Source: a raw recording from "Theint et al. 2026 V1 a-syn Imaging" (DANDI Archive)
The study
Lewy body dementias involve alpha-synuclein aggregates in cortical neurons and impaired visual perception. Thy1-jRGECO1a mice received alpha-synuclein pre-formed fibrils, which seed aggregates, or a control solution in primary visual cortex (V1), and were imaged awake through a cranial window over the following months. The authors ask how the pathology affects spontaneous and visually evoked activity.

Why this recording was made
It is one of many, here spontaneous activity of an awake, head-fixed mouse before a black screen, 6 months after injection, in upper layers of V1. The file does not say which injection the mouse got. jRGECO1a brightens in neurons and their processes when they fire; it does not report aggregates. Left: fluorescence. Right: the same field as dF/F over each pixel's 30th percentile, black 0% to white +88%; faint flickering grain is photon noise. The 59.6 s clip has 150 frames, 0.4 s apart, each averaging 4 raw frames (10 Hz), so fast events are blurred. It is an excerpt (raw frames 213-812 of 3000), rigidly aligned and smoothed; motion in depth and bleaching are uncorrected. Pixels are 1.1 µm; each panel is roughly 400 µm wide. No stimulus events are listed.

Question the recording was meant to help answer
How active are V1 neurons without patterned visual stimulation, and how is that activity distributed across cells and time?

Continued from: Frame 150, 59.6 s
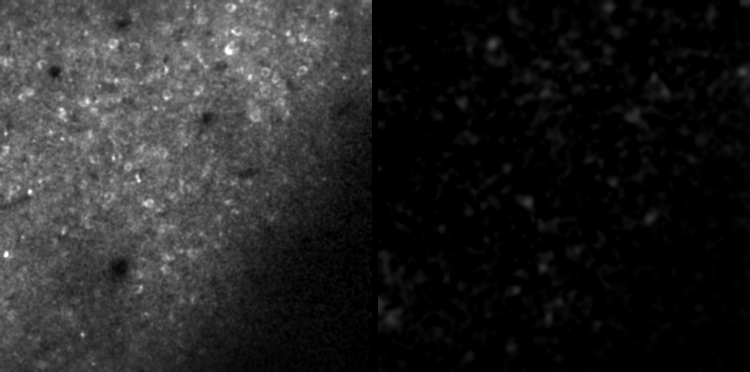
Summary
Excitatory neurons in upper-layer V1 fire without patterned input through recurrent, thalamic and arousal-related drive; jRGECO1a reports the resulting calcium as an indirect trace of spiking. In Thy1 mice its half-decay is only about 0.11-0.18 s (measured under anaesthesia, PMC6181368), so cells that stay bright for a second or more are probably still firing. Here the network alternated between near-quiet and brief shared engagement. It began sparse (0.0 s) and rose sharply at 0.4 s. Neuropil swings of about 10% recurred, with the strongest rises at 0.4, 18.4 and 31.2 s and the deepest drop at 54.0 s; about sixteen somata were raised at both 0.4 and 16.4 s. Strong events were concentrated in single cells: one upper-left soma at 18.4-20.0 and again at 22.0-22.8 s, a far-left soma at 31.2-32.0, 33.6-40.0 and 53.2-53.6 s, and the upper-centre soma repeatedly from 29.2 to 50.8 s. Weaker, wider recruitment returned at 46.8, 50.4-52.4 and 58.0 s, largely with changing members, before near-quiet at 59.6 s. The tissue shifted slightly at some moments, most clearly at 0.4 and 31.2 s. Most field-wide swings came without such a change, and steady bright puncta did not follow them, so changing synaptic and axonal activity is the likelier cause.

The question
The movie answers this partly. Activity was sparse: typically about five sites, and at most sixteen, stood clearly above the field at once. It was unevenly distributed: ten of 121 sites that were ever clearly active supplied about a third of all active moments, and the busiest was raised in 28% of frames. In time it was intermittent, with staggered onsets but a real shared component: the number of active cells fluctuated more than it did when each cell's record was shifted independently, and it rose and fell with the neuropil. It gives no firing rates: frames are averaged, the brightest events are clipped, the lit field is incomplete and small tissue shifts remain. Neuropil fluorescence also slid by about 9% from the first to the last ten seconds, so part of the quieter ending may be baseline drift. Without injection identity, controls or behaviour, no effect of alpha-synuclein or arousal can be judged.

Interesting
1. A far-left soma and a cell just below the field's centre, about 250 µm apart, were raised together at 6.4 and 31.6 s, which hints at a recurring ensemble. Across the minute they coincided in six frames against about 3.5 expected from time-shifted records, so this is not distinguishable from chance. Confidence in an ensemble is low. Test with the full recording.

2. The strongest events look like filled discs, whereas resting cells are rings. Most of this is probably the display reaching its ceiling: active cells that stayed below it kept nearly the same balance between centre and rim. The indicator carries a nuclear export signal, and nuclear filling was not seen in these mouse lines (PMC4846379, PMC6181368). A few cells did fill in somewhat, perhaps through out-of-focus light. Confidence is moderate. Test with unclipped data and a nuclear marker.

3. Many small puncta stay bright throughout, with little dF/F and no link to the neuropil swings. They may be jRGECO1a held in lysosomes, which is reported in these Thy1 lines (PMC6181368), or age-related lipofuscin. Confidence that they are stable is high, but their identity is a guess. Test with LAMP1 staining and spectral imaging, comparing fibril-injected and control mice.

